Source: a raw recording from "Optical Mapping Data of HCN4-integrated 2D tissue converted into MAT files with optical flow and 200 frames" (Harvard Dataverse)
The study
The deposit holds 25 high-speed optical mapping recordings of cultured 2D cardiac tissue described as HCN4-integrated (HCN4 is a pacemaker channel), with optical-flow variables not shown here. The project README lists neonatal rat ventricular cardiomyocytes and calcium imaging; both are inferred to apply. The location of HCN4 cells, the indicator, and any pacing or drug are not recorded.

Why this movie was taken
It is one of the collection, not chosen for its content, and may be uneventful. File-name code 3 is undocumented (perhaps dish or camera position); movies sharing a code are mostly repeat recordings of one tissue. Single panel. Grey level is the authors' normalised signal, brighter meaning higher intracellular calcium (inferred); it shows change over time, not anatomy or single cells. Contrast is fixed (-0.4 black, 1.0 white). Dark grey can be resting tissue or no tissue. The baseline was removed, apparently by a temporal high-pass filter, so dips below it and slow recovery can be filter effects. A 3 x 3 pixel spatial filter is listed. The 300 frames are each the mean of two, covering stored frames 201-800 of 4000; 164 x 164 pixels enlarged 2x. Frame rate and pixel size are unknown.

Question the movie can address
How does the signal vary across the field and over time, if at all?

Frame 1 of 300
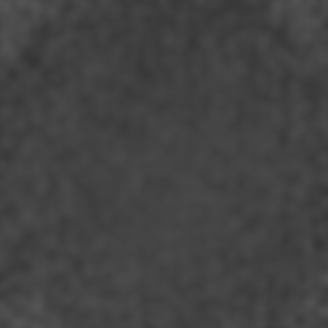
The tissue is a cultured sheet of heart muscle, probably neonatal rat ventricular myocytes, with the pacemaker channel HCN4 added to cells whose location is not recorded. In such sheets, an action potential opens L-type calcium channels, and the calcium that enters triggers a larger release from the sarcoplasmic reticulum through ryanodine receptors. SERCA and the sodium-calcium exchanger then clear it. Gap junctions pass depolarising current to neighbouring cells, so each beat normally crosses the sheet as a calcium wave. HCN4 carries an inward "funny" current at negative voltages, which can drive resting cells back toward threshold and could make part of the sheet a pacemaker. The recording can test whether calcium rises at all, where a rise begins, and how it spreads and repeats.

At this moment the sheet is most likely in diastole, between beats, with cytosolic calcium low everywhere: the signal sits close to its baseline across the whole field, with no wavefront and no active focus. The faint mottling, slightly stronger toward the edges and corners, is within what noise would give and need not mark differences between cells. One frame cannot separate resting myocytes from areas without tissue, or a pause between beats from lasting quiescence.

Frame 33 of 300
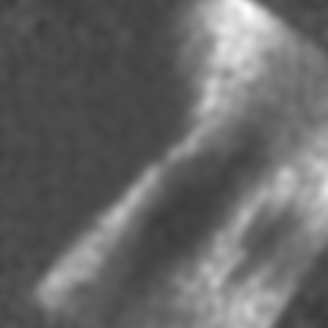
The sheet has fired a beat from one site inside the field, so the earlier quiet was a pause between beats. By about frame 17 calcium rises in a small, elongated patch below and right of centre; by frame 22 activity has become a hollow ring, which then expands outward as gap junctions pass excitation to resting neighbours. The ring stretches about five times faster along one diagonal than across it. Alignment of myocytes that way (not visible here) would favour this, but aligned neonatal rat cultures usually show only about 1.4- to 2.3-fold anisotropy [PMC4459200], so weak lateral coupling or low excitability around the focus probably adds to it.

Calcium release at the focus is weak, peaking at about 0.15 units against 0.4 to 0.8 where the wave has since spread. Fewer or altered myocytes there, perhaps including HCN4 cells, could explain this, but so could dye or normalisation.

By frame 33 two flanking fronts are separating, and cells between them are near baseline, consistent with calcium reuptake by SERCA, though the high-pass filter may hasten that fall. The upper-right corner stays dark behind a sharp border, possibly tissue edge or unexcited cells. HCN4 pacemaking could explain the focus, but so could pacing or other spontaneous activity.

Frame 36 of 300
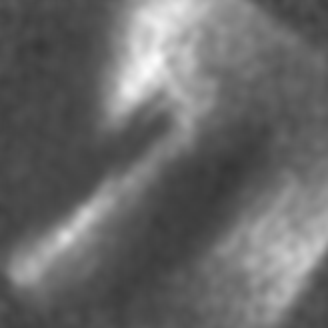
The wave is now invading the resting left side of the sheet unevenly. Near the top, the front sweeps rapidly into quiescent myocytes and sends a strong tongue of calcium release back down the same diagonal that was the fast axis of the first ring. The middle of the front barely advances and its signal weakens, so a wedge of cells still at baseline remains between tongue and band, with excited tissue on two sides. This fits slow cross-fibre conduction: cells there may pass too little current through gap junctions to bring the next row to threshold quickly, so the wave goes around. A patch of poor coupling or low excitability would look similar.

On the lower right, the pocket of low calcium has filled, and activity stops at a straight border that does not move, then fades. That suggests a tissue edge or inexcitable cells. Behind both fronts calcium is falling, and no second focus is visible.

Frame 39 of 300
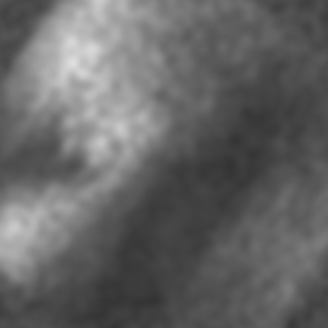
The two arms of the wave are closing on the last resting cells at the left. The upper tongue has merged with the slow middle band, and cells at the inner end of the wedge have released calcium in turn, so that part of the wedge was excitable and had been waiting for enough current. Slow conduction or weak coupling therefore fits better than inexcitable tissue. What remains at baseline is a narrowing notch opening to the left edge. Where the arms met, no new wave runs back into the low-calcium tissue behind them, as expected if those cells are still refractory.

The upper arm has also swept across the upper left, where activity now ends at a sharp, straight border resembling those on the right. This is probably another tissue edge, though later frames must show that it stays put. Calcium is declining on the lower right, where cells fired earlier, consistent with SERCA and sodium-calcium exchange, perhaps exaggerated by the filter.

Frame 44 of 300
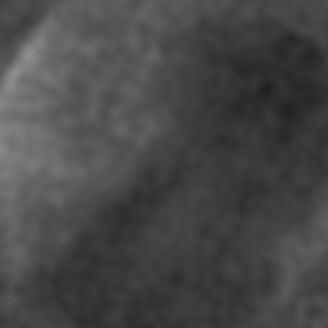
The beat has finished crossing the visible sheet, and the myocytes are now relaxing together. By frame 41 the cells in the left notch had released calcium too, so this tissue was excitable and simply late, most likely reached from both arms as they met. Calcium also peaked along the upper-left border, which has stayed in the same place while the signal beside it rose and fell. That strengthens the case for a tissue edge, though inexcitable cells beyond it remain possible. The strong release there may reflect excited cells with no neighbours left to drain their current, but uneven dye or normalisation could do the same.

Calcium then fell within about three frames, broadly in the order cells had fired: the upper right is lowest, the left still slightly raised. This fits SERCA and sodium-calcium exchange, although the dip below baseline may be the filter. No returning wave or new focus appears, so there is no sign of re-entry in this field so far.

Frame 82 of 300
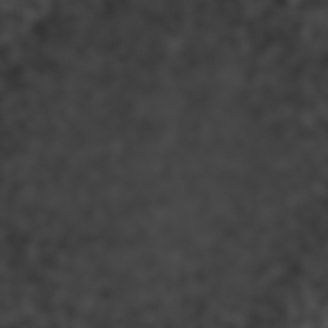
The sheet has completed its relaxation and returned to diastole. The last raised calcium, in late-firing cells along the upper-left border, is faint at frame 50 and gone by about frame 53. At that time almost all the tissue sits below baseline, and it then recovers slowly, first around the original focus and last near the borders, until the field is nearly uniform by about frame 76. The upper-left border dips deepest only at frames 58-59. Recovery follows firing order closely, and the dip is deepest where the transient was largest. The dip is therefore tied to each region's own transient, but a high-pass filter would produce exactly that, so it is weak evidence that calcium truly undershot.

The corners beyond the sharp upper-left, upper-right and lower-right borders stayed near baseline while adjoining cells dipped. They therefore had neither transient nor undershoot, which strengthens the case for bare dish or inexcitable cells there.

No second beat or re-entry appears. HCN4 current could be depolarising pacemaker cells toward threshold now, but a subthreshold voltage drift would probably not show in a calcium signal.

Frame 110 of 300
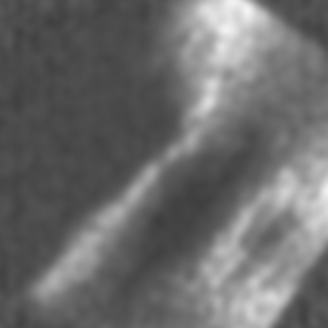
The sheet has fired a second beat from the same focus below and right of centre. Those cells were still at baseline at frame 91, show a faint calcium rise by 92-93 and form a hollow ring by 98, so the interval is about 76 frames. A fixed source is therefore at work: HCN4-driven or other automatic cells, or local pacing. One interval cannot establish a steady rhythm. Quiet throughout the visible sheet beforehand argues against re-entry within this field as the trigger.

The wave again runs fastest along the same diagonal, reaching the bottom edge by frame 102 and the right edge by 104, then spreads sideways as two flanking fronts while calcium falls between them. In the lower right, active cells again surround a low-calcium pocket. This repeated path suggests that stable tissue structure, such as fibre direction and coupling, guides conduction. Activity also stops at the same upper-right and lower-right borders, further supporting tissue edges or inexcitable cells there. The left side is still resting.

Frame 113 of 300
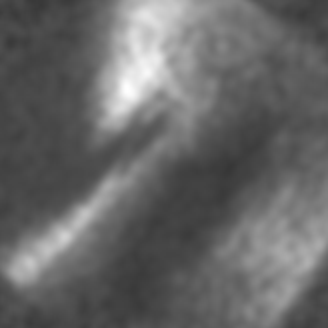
The second wave is invading the left side by the same route as the first. At the top, excitation sweeps quickly into resting myocytes, and from frame 111 a tongue of calcium release runs down the fast diagonal, becoming the strongest signal in the field. The slow band beside it creeps sideways, weakest near its upper end, again leaving a wedge of unfired cells. A fainter finger has started at the wedge's inner end, parallel to the tongue, as expected if aligned cells pass current most easily lengthwise.

This closely matches frame 36, 77 frames earlier, so the detour and slow zone probably reflect lasting features such as fibre direction, coupling or local excitability. A chance block during one beat is less likely, though incomplete recovery recurring at this rate remains possible.

In the lower right, the pocket has filled and calcium is now falling, with activity still confined by the same border. No wave emerges from there, consistent with refractory cells behind the fronts.

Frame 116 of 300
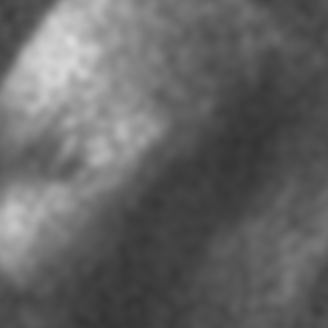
The second wave has nearly finished invading the left side, again closing on the last resting myocytes from two arms. The upper arm sweeps to the upper-left border by frame 116 and stops at the same straight line as in the first beat, strengthening the case for a tissue edge or inexcitable cells. Meanwhile the tongue merges with the slow band by about frame 115 and cells at the wedge's inner end fire, leaving a shrinking notch at the left edge. Thin streaks of calcium entering it run along the fast diagonal.

The upper arm crosses that diagonal much faster than the middle of the band did. Fibre direction alone therefore explains the slow zone poorly; locally weak coupling or low excitability probably contributes. Alternatively, excitation arriving from beyond the top of the field could make the upper arm look fast.

Calcium is falling on the lower right and behind the fronts, and no wave re-enters that tissue, as expected if it is still refractory.

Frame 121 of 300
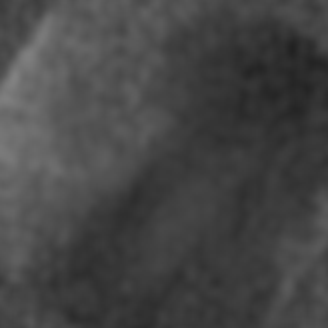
The second beat is ending because the wave has run out of resting myocytes. Cells in the left notch begin releasing calcium by frame 117 and are filled in by frame 118, with the last strong signal at the left edge. Nothing propagates back afterward, as expected where the two arms meet refractory tissue and the remaining front reaches a boundary.

Calcium along the upper-left border again peaks highest, around frames 117-118, then falls steeply by frame 121. Its recurrence makes chance unlikely. Cells at an edge, with no neighbours to drain their current, could contribute, but stable differences in dye or normalisation, or contraction shifting the edge across pixels, could too.

Relaxation again follows firing order, consistent with SERCA and sodium-calcium exchange: the left remains slightly raised, the upper right is lowest, and tissue around the focus is already drifting up from its dip, possibly a filter effect. This resembles frame 44, 77 frames earlier, so conduction and recovery both repeat closely.

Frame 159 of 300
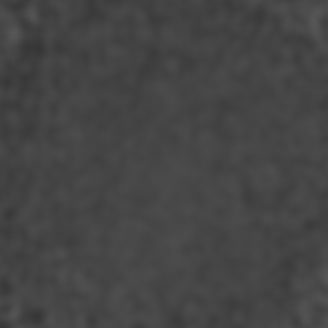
The sheet has relaxed from its second beat and is back in diastole, with the myocytes presumably clearing calcium through SERCA and sodium-calcium exchange as before. Late-firing cells along the upper-left border still hold slightly raised calcium at frame 127, when tissue around the focus has already recovered. By about frame 135 that border has swung to the deepest dip on the left, then drifts back until the field is nearly uniform by about frames 153-159. The dip is deep where the transient had been strongest, which a high-pass filter would also produce, so a true calcium undershoot remains doubtful.

The corners stay near baseline while neighbouring cells dip, now including the lower left. The four borders form two nearly parallel pairs at right angles, and one pair runs along the fast diagonal. This suggests a rectangular sheet or substrate with myocytes aligned along its sides, although a rectangular aperture could also cut off the view.

No third beat, second focus or returning wave is visible. If the source keeps its interval of about 76 frames, the next rise should begin near the same focus around frames 168-169; its timing will test for steady pacing.

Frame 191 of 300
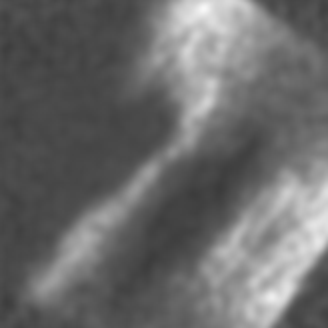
The sheet has fired a third beat from the same focus, about four frames later than a fixed interval would predict. Those cells are at baseline at frame 170, show a faint rise at 173 and form a hollow ring by 179. The interval has therefore grown from about 76 to about 80 frames, which fits an automatic source, perhaps HCN4-driven, better than strictly regular external pacing, though two intervals cannot show a trend.

Excitation again ran first along the fast diagonal, reaching the bottom edge by frame 183 and the right edge by 184, then spread sideways. Close to the focus both flanks are equally slow, taking some 15 frames to move about a sixth of the field width, so slow conduction belongs to a zone on both sides of the focus. The flanks look different by frame 191 because the lower-right region is also filled by waves curling in from the ends of the diagonal. The left band, thin and pinched at its middle, still advances alone. Weak lateral coupling or low excitability in this zone probably adds to cross-fibre slowing.

Strong calcium release at the top is beginning the familiar detour into resting tissue, while calcium falls between the flanks.

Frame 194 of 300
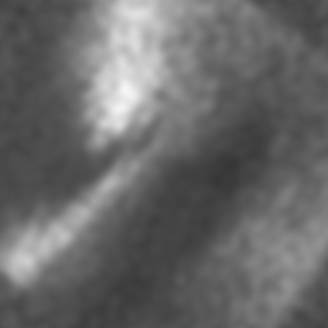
The third beat is taking the same detour around the slow zone, now for a third time, so stable tissue properties rather than chance block set this path. From frame 192 a tongue of strong calcium release runs down the fast diagonal from the top. Its leading side sweeps well into resting myocytes by frame 194, while the middle of the slow band creeps forward and stays weak. Cells at the wedge's inner end fire as a faint finger at frames 192-193, then partly join the tongue, leaving a narrow slit of unfired tissue open toward the left.

The band's lower end behaves differently: it brightens and reaches the left edge by frame 194, with faint activity spreading ahead. Slow conduction is therefore concentrated in the middle. Cells there may have fewer unexcited neighbours draining current near the probable lower-left tissue border, though local coupling or dye could differ.

Calcium falls quickly in the upper and lower right, with no returning wave, again as expected of refractory tissue.

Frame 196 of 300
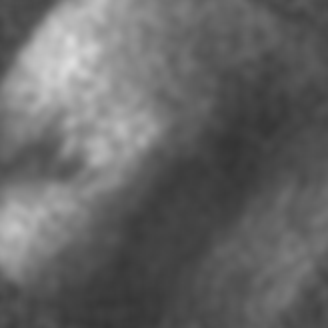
The third wave is closing on the last resting myocytes from two sides. The upper arm crosses the upper left in only two frames, reaching its fixed border by frame 196, while the middle of the slow band moves little. The slit between them is still unfired at frame 195 but has released calcium by 196. Its cells lay between two excited regions, so current from both sides probably brought them to threshold. No wave runs back from this junction into the tissue behind, as expected if it is refractory.

The remaining notch at the left edge is being narrowed from below too, as the band's lower end broadens upward. Calcium in the tongue has already dropped well below its frame 194 peak, suggesting prompt reuptake, perhaps sharpened by the filter. The lower right keeps relaxing.

This stage came at about frames 39 and 116, so the delay from focus to left side, as well as the path, is nearly constant from beat to beat. Progressive conduction failure over these three beats is therefore unlikely.

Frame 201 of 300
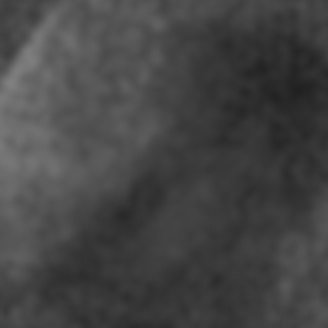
The third beat ends as the last resting myocytes fire and the wave runs out of excitable tissue. Cells in the left notch release calcium as streaks along the fast diagonal at frame 197 and have filled in by 198. Calcium along the upper-left border again peaks highest, at frames 197-198, then shrinks to a thin rim as relaxation follows the wave to the edge. By frame 201 the upper right is lowest, tissue around the focus is slightly less dipped than the band beside it, and nothing propagates back.

Notch cells rise and largely relax within about four frames of a cycle nearly 80 long, although the filter may shorten this. Such a long rest makes incomplete recovery a less likely cause of the slow zone.

The notch fired after intervals of about 76.4 and 80.2 frames, and the rest of the sheet lengthened its interval by the same amount to within a few tenths of a frame. The unevenness is therefore real and arises at the source, which favours biological automaticity over strictly regular pacing, although irregular pacing is not excluded.

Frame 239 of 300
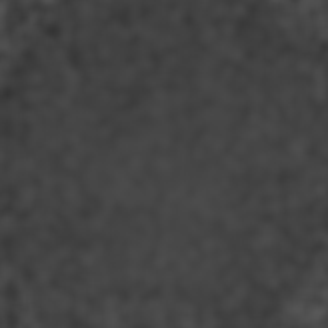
The sheet has relaxed from its third beat and is back in diastole, with the myocytes presumably returning calcium to the sarcoplasmic reticulum and expelling it as before. The late-firing cells along the upper-left border hold the last slightly raised calcium, still visible at frame 207, when tissue around the focus is already near baseline. That border reaches its deepest dip by about frames 215-216, some 18 frames after its peak, much as in the second beat. The dip thus trails each region's transient, as the high-pass filter would produce. By about frames 233-239 the field is nearly uniform.

No local calcium rise interrupts this rest, so there is no sign of an extra beat, a second focus or widespread spontaneous release, although release in single cells would probably be lost. HCN4 current may be bringing the source toward threshold, unseen here. If the last interval of about 80 frames repeats, the focus should fire again near frame 253; another late beat would argue further against steady pacing.

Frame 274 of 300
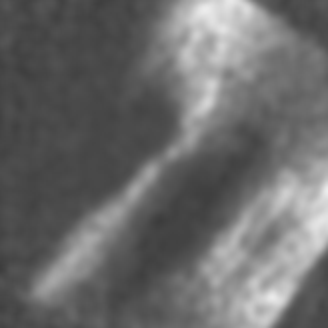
The sheet has fired a fourth beat from the same focus, about three frames later than predicted. Those cells are still at baseline at frame 251, begin a faint calcium rise at 256 and form a hollow ring by 262. Excitation then reaches the bottom edge by 266 and the right edge by 268, and the flanks at 274 resemble frame 191, so conduction keeps its usual pace and the delay arose at the source. The interval has gone from about 76 to 80 to 83 frames. This suggests gradual slowing, which suits biological automaticity, perhaps HCN4-driven, better than fixed-rate pacing, though three intervals could also be beat-to-beat variability.

The active band is thin around the focus and in the slow zone, but broad toward the right edge. Calcium transients in the slow zone are weak but not brief, lasting about 6 frames against 4 elsewhere, partly through spatial blur. The thin band there therefore reflects slow conduction: current from few cells may be feeding many at the focus, and lateral coupling may be weak on both sides of it. The left is still resting, while excitation at the top begins the familiar detour.

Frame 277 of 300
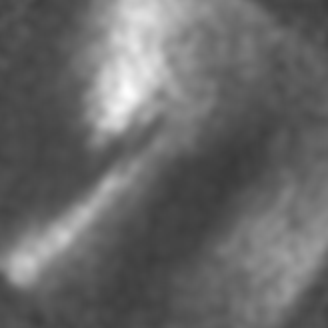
The fourth beat is taking the same detour around the slow zone, so the longer pause before it did not restore conduction there. From frame 275 a tongue of strong calcium release grows down the fast diagonal and by 277 spreads left into resting myocytes, while the middle of the band creeps only slightly. A faint finger again leaves a narrow unfired slit at the wedge's inner end, and the band's brighter lower end reaches the left edge. Stable weak coupling or low excitability remains the best explanation.

The tongue's leftward side is diffuse but its side facing the slit is sharp. Because calcium takes time to rise, a fast front spreads that rise over more cells, so this contrast also points to fast invasion of the upper left and slow conduction in the wedge.

The tongue fired after intervals of about 76, 80 and 83 frames. These match the intervals near the focus to within about half a frame, supporting gradual slowing at the source with travel time almost unchanged. The lower right is relaxing, and no wave returns through it.

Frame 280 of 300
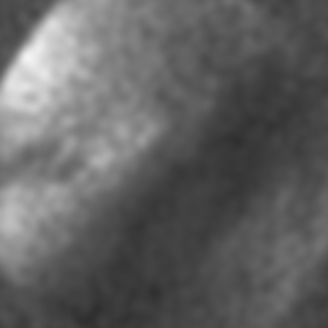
The fourth wave is using up the last resting myocytes on the left. The upper arm crosses the upper left in about two frames. By frame 279 it has reached the upper-left border, where calcium climbs to its peak at frame 280 and stops at the same line. Cells there go from baseline to near peak in about two frames, as expected of a rapid, triggered sarcoplasmic release rather than slow diffusion of calcium between cells.

The slit fires from its inner end outward over frames 278-280, while the band's lower end broadens upward. The remaining notch is therefore being closed from above, below and within, with streaks of early release along the fast diagonal, probably following aligned cells. The tongue has already dimmed, and no wave returns through it, again consistent with refractoriness.

This stage matches frame 197, about 83 frames earlier. Travel time remains steady, so the lengthening interval most likely arises at the source.

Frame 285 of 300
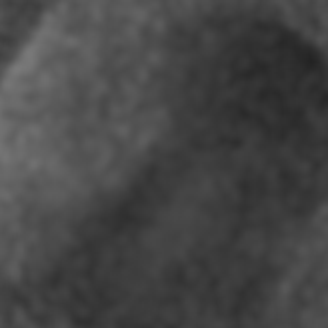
The fourth beat ends as the last resting myocytes fire and the wave runs out of excitable tissue. Cells in the left notch have released calcium by frame 281, and their raised signal fades last among the inner tissue, leaving a faint ridge there through about frame 284. This is probably the seam where the arms collided, each meeting the other's refractory cells. Along the upper-left border calcium stays at its peak through frame 281, then narrows to a rim and falls to about a quarter of that peak by 285.

Relaxation again follows firing order: the upper right is lowest, while tissue around the focus is already recovering from its dip, perhaps through the filter. Nothing propagates back.

The notch filled near frames 41, 118, 198 and 281, giving intervals of about 77, 80 and 83. That steady lengthening favours a slowing biological source over fixed-rate pacing, though it cannot show that HCN4 drives it.

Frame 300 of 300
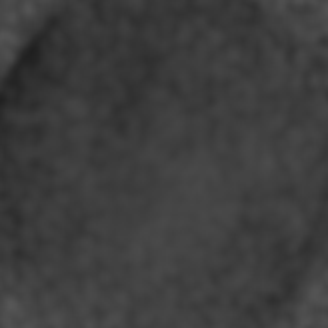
The sheet is relaxing from its fourth beat, each region in the order it fired, as its myocytes presumably return calcium to the sarcoplasmic reticulum and export the rest. Around the focus, an elongated patch along the fast diagonal is back near baseline by about frames 287-290, so recovery retraces the first spread of excitation. Cells along the upper-left border still hold slightly raised calcium at frame 290, then dip most deeply around frames 299-300, some 18 to 19 frames after their peak. The lower-right border does likewise but earlier, about 15 frames after its own peak, as expected of cells that fired sooner. These similar lags still suit a filter effect. The corners again stay near baseline.

No new focus or returning wave appears, and a fifth beat would not be due until after the recording ends. Across four beats, one stable source and one stable conduction path fit best, with each interval longer than the last. Whether HCN4 drives the source remains unresolved.

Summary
This sheet, inferred to be neonatal rat ventricular myocytes, behaves as an electrically coupled tissue driven by one stable source. Excited cells release calcium, pass current to resting neighbours, presumably through gap junctions, and then relax, presumably by SERCA uptake and sodium-calcium exchange. Four beats began at the same focus below and right of centre, near frames 16, 92, 173 and 256. Each wave ran fastest along one diagonal, probably the fibre direction, and split into two flanks. Both flanks were slow near the focus. The right one was soon overtaken by waves curling round from the ends of the diagonal; the left one crept on until an upper arm swept around it near frames 36, 113, 194 and 277. The arms closed on the last resting cells near frames 41, 118, 198 and 281, about 24 frames after onset, then activity died out with no re-entry seen. The sheet was quiet at frames 1, 82, 159 and 239. By frame 300 it was still relaxing, with late-firing border cells below baseline, probably partly through the filter. HCN4's role cannot be identified; the uneven intervals make fixed-rate pacing unlikely.

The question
The movie answers this clearly for the pattern and only partly for the cause. The signal varies as four discrete, sheet-wide calcium waves separated by near-uniform rest, at intervals of about 76, 80 and 83 frames. Frames 22, 179 and 262 show the ring around the focus; 33 and 191 the separated flanks; 36, 113, 194 and 277 the detour; and 41, 118, 198 and 281 the final closure. Across the field, peak signal climbs from about 0.15 units at the focus to about 0.5 in typical tissue and 0.8 or more near the upper-left border. The corners beyond four straight borders show little change. These borders form a rectangle with sides along and across the fast diagonal, suggesting an aligned, rectangular sheet, or an aperture. Without frame rate or pixel size, beat rate and conduction velocity cannot be given in physical units.

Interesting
First, the focus sits in a zone where calcium release is weak and conduction slow on both sides, in all four beats. Apparent anisotropy there is about fivefold, beyond the 1.4 to 2.3 reported for aligned neonatal rat cultures [PMC4459200], and the upper arm crosses the same diagonal several times faster, so fibre direction alone is not enough. Weak coupling helps engineered pacemaker tissue drive its neighbours [PMC6864514], and depolarising non-myocytes can both slow conduction and start beats [PMC7904933]; either could apply here, but this is a guess. Other recordings sharing the file code begin at the same focus. In one of them (1209) the wave takes about 40 frames to escape the zone, so its place is stable but its severity is not, and a purely structural cause is less certain. Connexin-43, HCN4, fibre and cell-type staining, plus voltage mapping, would separate these.

Second, intervals lengthened from 76.4 to 80.2 to 83.3 frames while travel time changed by less than a frame, so the change arose at the source. A lasting slowdown is not established: intervals in recording 1228 go 77, 83, 79, and in 1232 they shorten from 66 to 63. A variable biological source fits best, with moderate confidence. Activation times across all 4000 stored frames would test this; ivabradine and a map of HCN4 cells would test HCN4 dependence.

Third, calcium peaked along the upper-left border each time, only slightly above the upper tongue. Edge cells may excite strongly because they lack neighbours drawing current, but normalisation, dye or motion could mimic this, and some cells there reach the display ceiling; confidence is low. Ratiometric dye, raw fluorescence and a contraction blocker would help.

